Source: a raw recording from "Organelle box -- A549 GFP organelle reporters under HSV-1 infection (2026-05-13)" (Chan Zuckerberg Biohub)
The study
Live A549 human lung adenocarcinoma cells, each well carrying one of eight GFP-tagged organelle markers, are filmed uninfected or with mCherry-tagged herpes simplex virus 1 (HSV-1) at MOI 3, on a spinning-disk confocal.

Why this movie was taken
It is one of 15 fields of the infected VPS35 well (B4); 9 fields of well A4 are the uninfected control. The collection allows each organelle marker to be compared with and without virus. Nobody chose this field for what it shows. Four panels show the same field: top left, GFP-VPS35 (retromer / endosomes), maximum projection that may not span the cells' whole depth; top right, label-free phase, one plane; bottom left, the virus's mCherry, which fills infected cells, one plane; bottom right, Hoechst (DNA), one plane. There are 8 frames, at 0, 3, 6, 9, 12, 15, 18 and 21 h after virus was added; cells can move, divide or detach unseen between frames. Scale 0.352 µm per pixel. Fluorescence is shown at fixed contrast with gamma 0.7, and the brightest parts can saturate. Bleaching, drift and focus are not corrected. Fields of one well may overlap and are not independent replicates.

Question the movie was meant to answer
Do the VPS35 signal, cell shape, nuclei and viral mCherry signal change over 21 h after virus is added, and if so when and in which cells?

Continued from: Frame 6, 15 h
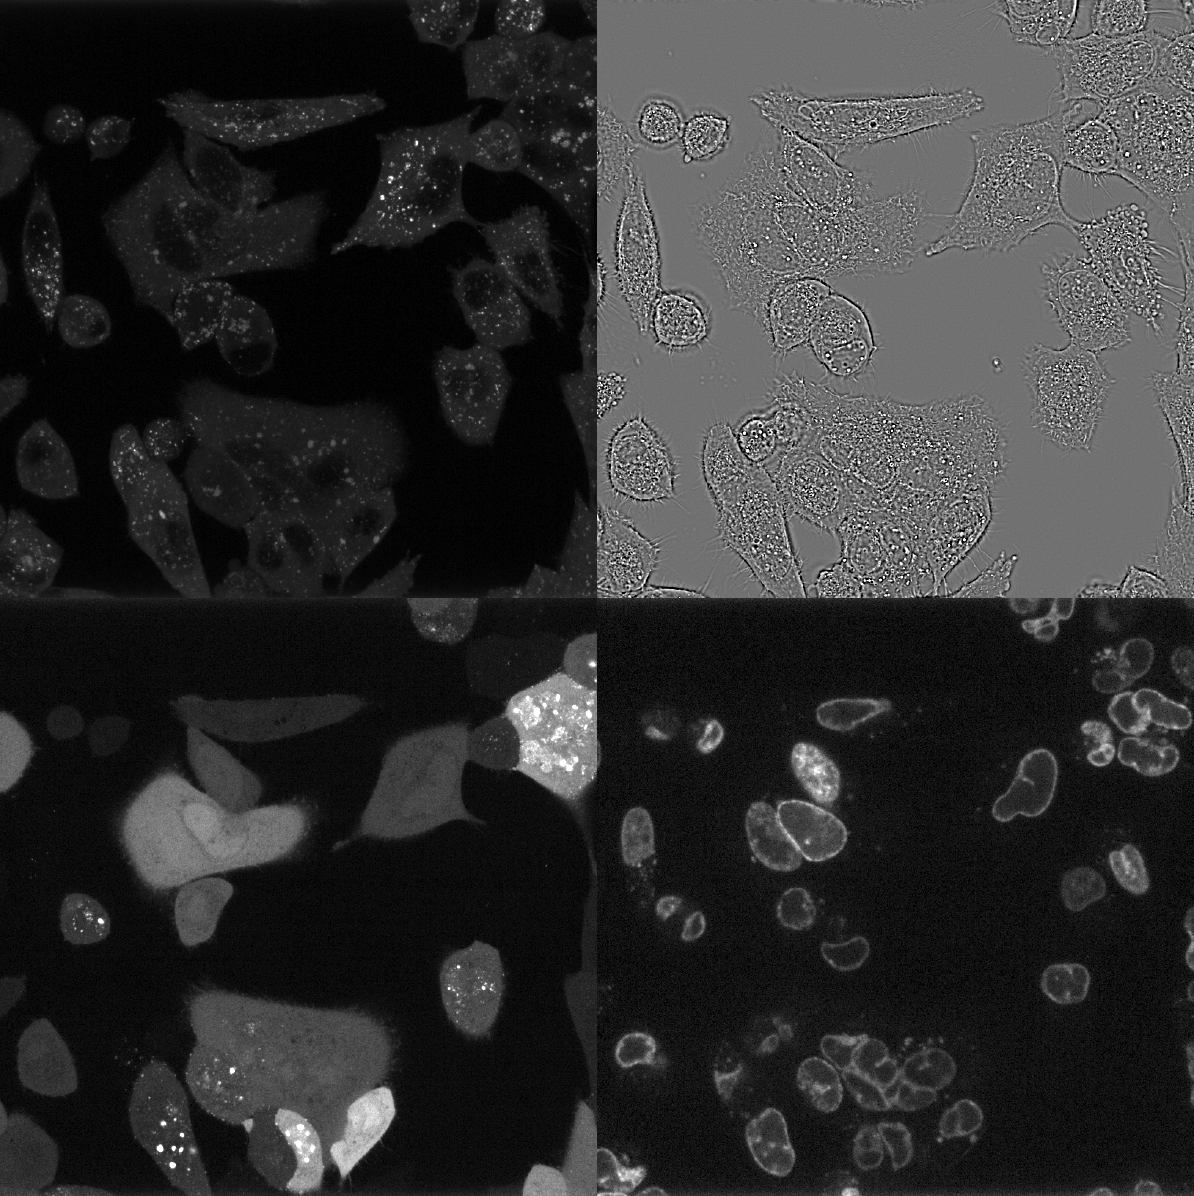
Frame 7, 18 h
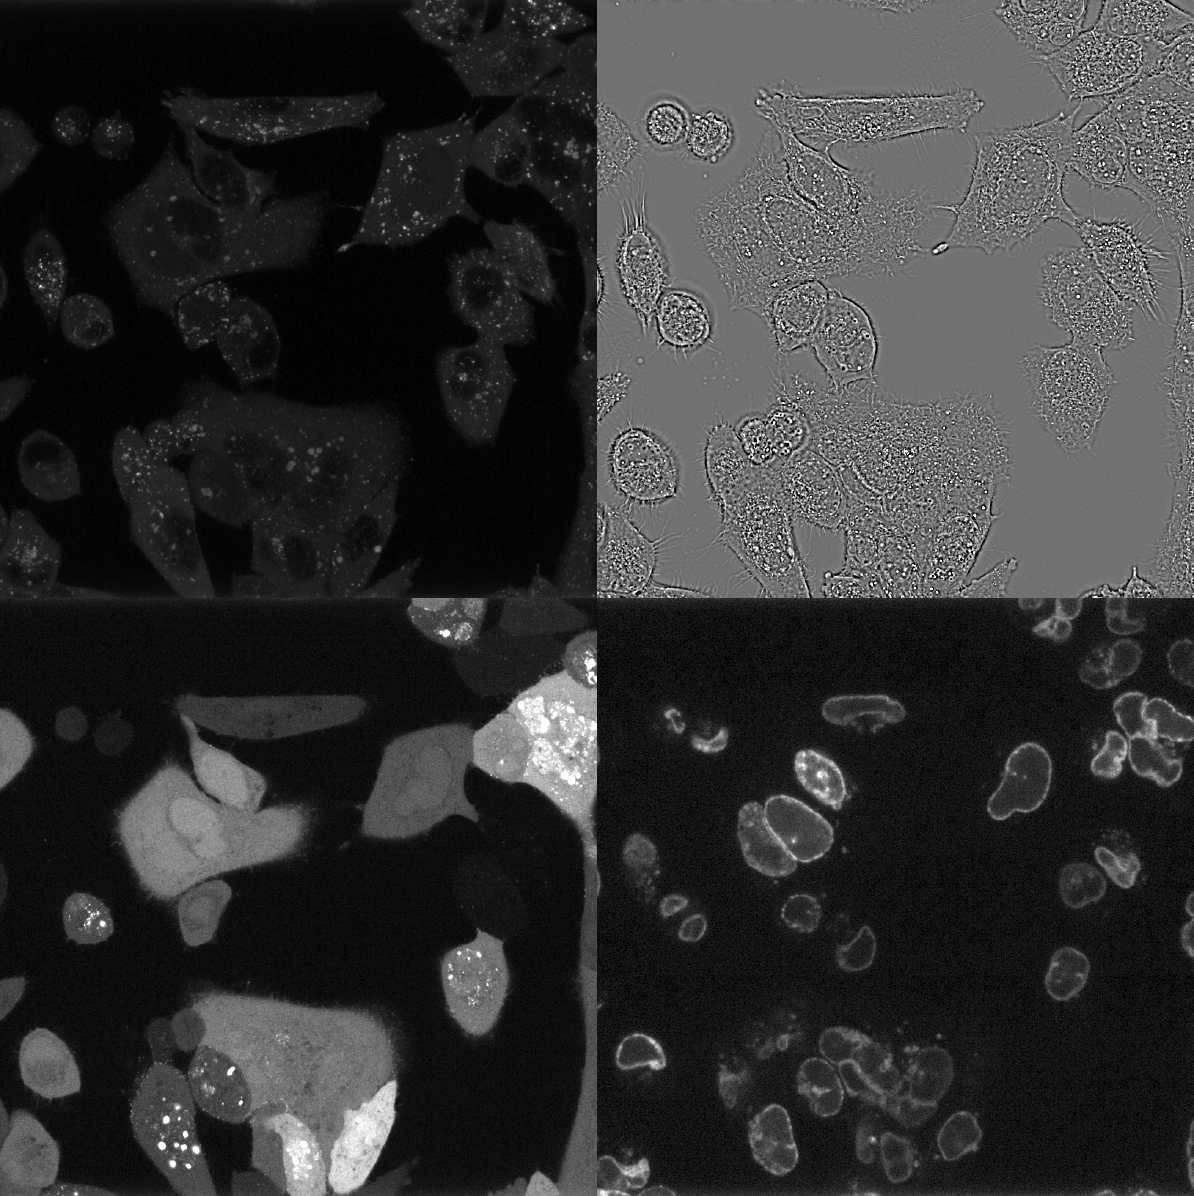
Viral expression is still climbing, at very different rates in neighbouring cells. The lower sheet has nearly doubled in mCherry while the punctate cell on its left has barely changed and now stands out as a dimmer, sharply bounded cell, so these two cytoplasms are separate. The sheet's even mCherry around several nuclei still favours fusion there.

The small, dim, rounded cell beside the bright upper-right cell mass has flattened against its neighbour and risen about fivefold in diffuse mCherry. Fusion could do this, but a step in mCherry and an edge in phase remain between them. The small tapered cell gained about as much signal in the same interval without merging, even overtaking the central fused cell it touches, so rapid expression is an adequate explanation.

The small tapered cell's chromatin is now clumped around dark gaps, perhaps as replication compartments expand. Faint mCherry appears in a right-hand cell. The rim-nucleus central neighbour remains negative, as does the left spindle cell, which has shortened, leaving retraction fibres. VPS35 still sits in puncta in positive and negative cells, so recruitment continues, but its signal is about half the starting level, against about three-quarters in uninfected cells, and has fallen in these negative cells too.

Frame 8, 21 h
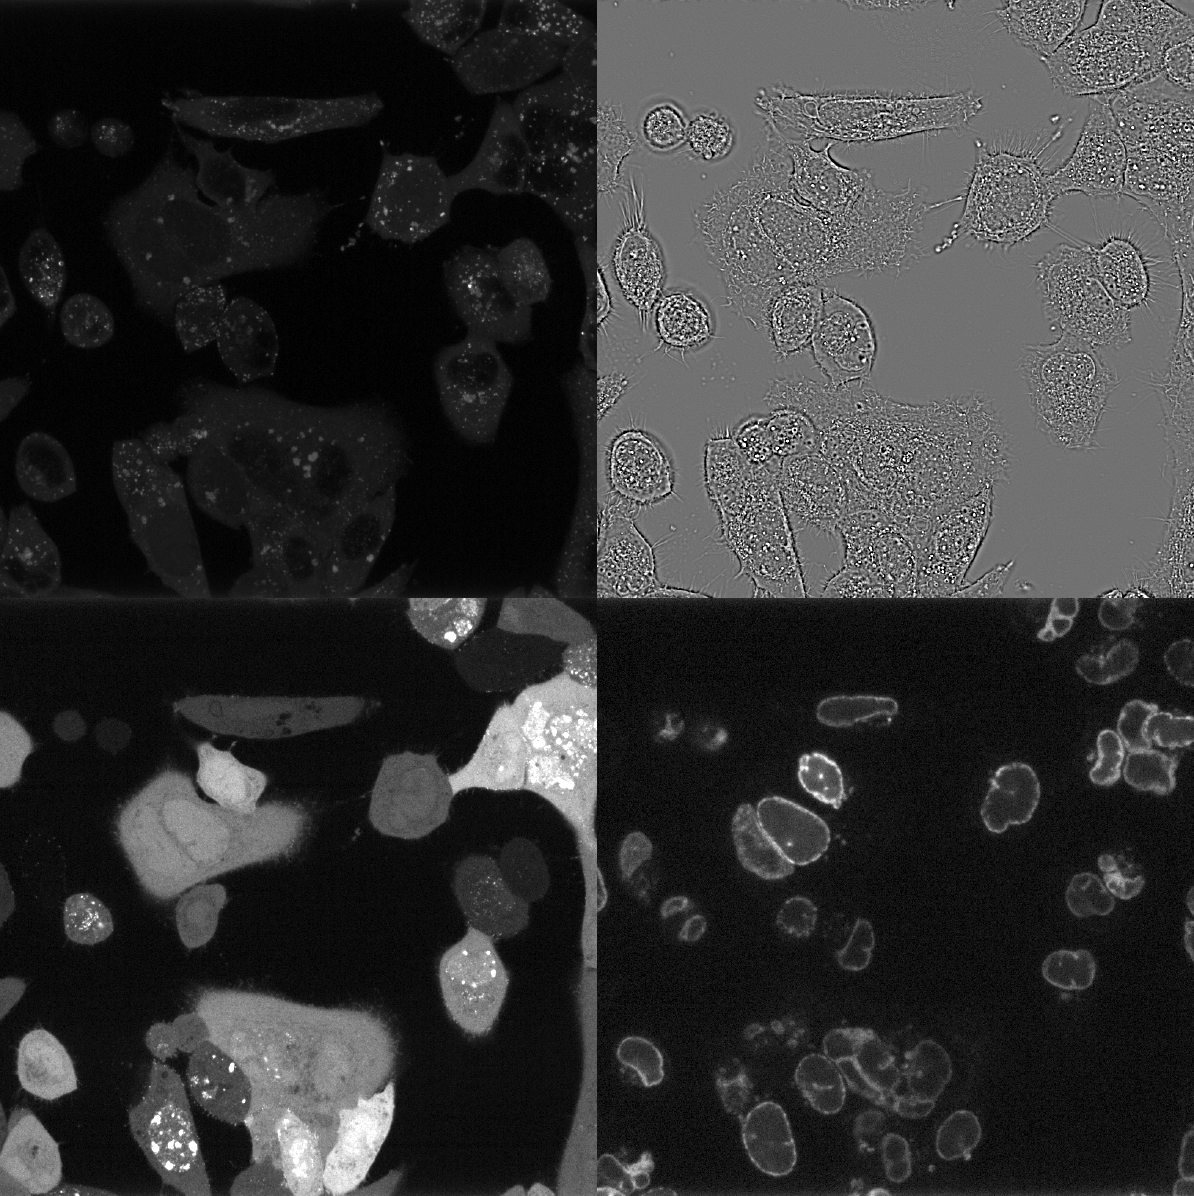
Late infection is now mostly intensifying, and cells that lagged are catching up. The faint right-hand cell has brightened and gained mCherry puncta, its dim spiky neighbour is now positive, and the flat cell at the upper right has also brightened. Delayed entry, slow expression or secondary spread could explain this staggered onset; even with one inoculation, onset can differ between cells by more than 3 h (PMC5671993).

Infected cells are also losing adhesion. The flat cell right of centre has drawn into a compact polygon, leaving beaded retraction fibres, while the spiky neighbour has rounded around a clumped nucleus. The small tapered cell has withdrawn its tail as mCherry rose, its chromatin still clumped and concentrated at the nuclear rim; viral cytoskeletal disruption is probable. The candidate fusion partner has brightened further but stays dimmer than the upper-right mass, with an edge still between them, so fusion there remains unproven.

mCherry bodies are larger in the lower punctate cell and more visible in the sheet. The crescent-nucleus central neighbour remains negative. VPS35 puncta persist, coarse in the sheet and finer in some other positive cells, so retromer is still on membranes. Yet the cells' VPS35 signal is down to about 45% of its 0 h level and detectable puncta per cell area to about 60%, while uninfected cells keep about three-quarters of their signal and all of their puncta density. Infection therefore probably lowers the visible retromer pool as well as redistributing it; reduced host synthesis is a likely contributor, but GFP signal cannot separate lost protein from thinner cells.

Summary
HSV-1 turns the nucleus into a site of viral DNA replication and then uses cytoplasmic membranes for envelopment and spread, while retromer, containing VPS35, recycles endosomal cargo. At 0–3 h, the cells were mostly spread, with VPS35 puncta, granular chromatin and no detectable mCherry; one rounded cell probably divided. By 6 h two compact cells clearly expressed mCherry, and several neighbours had rounded or narrowed without it. Between 3 and 9 h the cells drew in broadly, mostly ahead of the reporter. At 9 h expression reached more cells, two central cells had probably fused, with VPS35 and mCherry levelled across both, and one of their nuclei had a Hoechst rim, probably as replication compartments pushed host chromatin outward. By 12–15 h rim-stained nuclei were common, and the lower cells formed a multinucleate sheet with even mCherry, probably also through fusion. From 15 to 21 h, mCherry intensified, lagging cells became positive and mCherry bodies accumulated. Several cells contracted, leaving retraction fibres, yet many stayed attached. VPS35 remained punctate throughout, becoming coarser in the sheet, but faded more than in uninfected cells.

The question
Largely answered at the level of fields. Viral mCherry clearly changes: absent at 0 and 3 h, clear in two cells at 6 h, and present in most but not all cells by 21 h. Nuclei change from granular (0 h) to widely rim-stained (12–21 h), with the first convincing case in a well-spread cell at 9 h; such nuclei are rare in uninfected fields. Cell-covered area falls from 70% of the field at 3 h to 53% at 9 h and 48% at 21 h, while it rises in three uninfected fields, so the general retraction is associated with infection. Individual rounding is less specific, since mitosis and some mCherry-negative cells show it too. VPS35 signal within cells falls to about 45% of its 0 h level (43–47% in two other infected fields) against 73–79% without virus, and detectable puncta thin out only in infected fields. Bleaching explains part of the dimming; the excess fits host shutoff, which removes about 30% of cellular mRNA per hour in infected fibroblasts (PMC7925104), but altered cell thickness, GFP expression or focus could contribute. One infected and one uninfected well do not make independent replicates.

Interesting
1. The rounded central neighbour developed a rim-like, crescent nucleus by 15 h yet stayed mCherry-negative through 21 h, while its VPS35 signal fell by about 70%. It may be infected with little reporter expression, or stressed or dying. Confidence is low; staining for ICP4 and ICP8, with a caspase marker, would distinguish these.

2. Fusion seems selective. In the central pair, VPS35 and mCherry levelled out by 9 h and the nuclei came together by 12 h; the lower sheet has even mCherry around many nuclei. Adjoining cells nevertheless keep sharply different levels, and one brief match in brightness at 15 h was not a merger. Glycoprotein exposure or contact type may set the limit. Confidence is fairly high for the pair, moderate for the sheet and low for the cause. Mixing two differently labelled cell populations, or photobleaching one part of the sheet, would test cytoplasmic continuity; blocking gB or gD would test the mechanism.

3. mCherry forms large bodies in some cells but stays diffuse in others of similar brightness, while VPS35 coarsens in the sheet as it fades. The bodies could be viral assemblies, lysosomal deposits or reporter aggregates, perhaps linked to endosome remodelling. Their presence is clear, their identity is not. Matched z-stacks with VPS35, LAMP1 and capsid staining, then electron microscopy, would identify them; immunoblotting endogenous VPS35 would show whether retromer itself is lost.

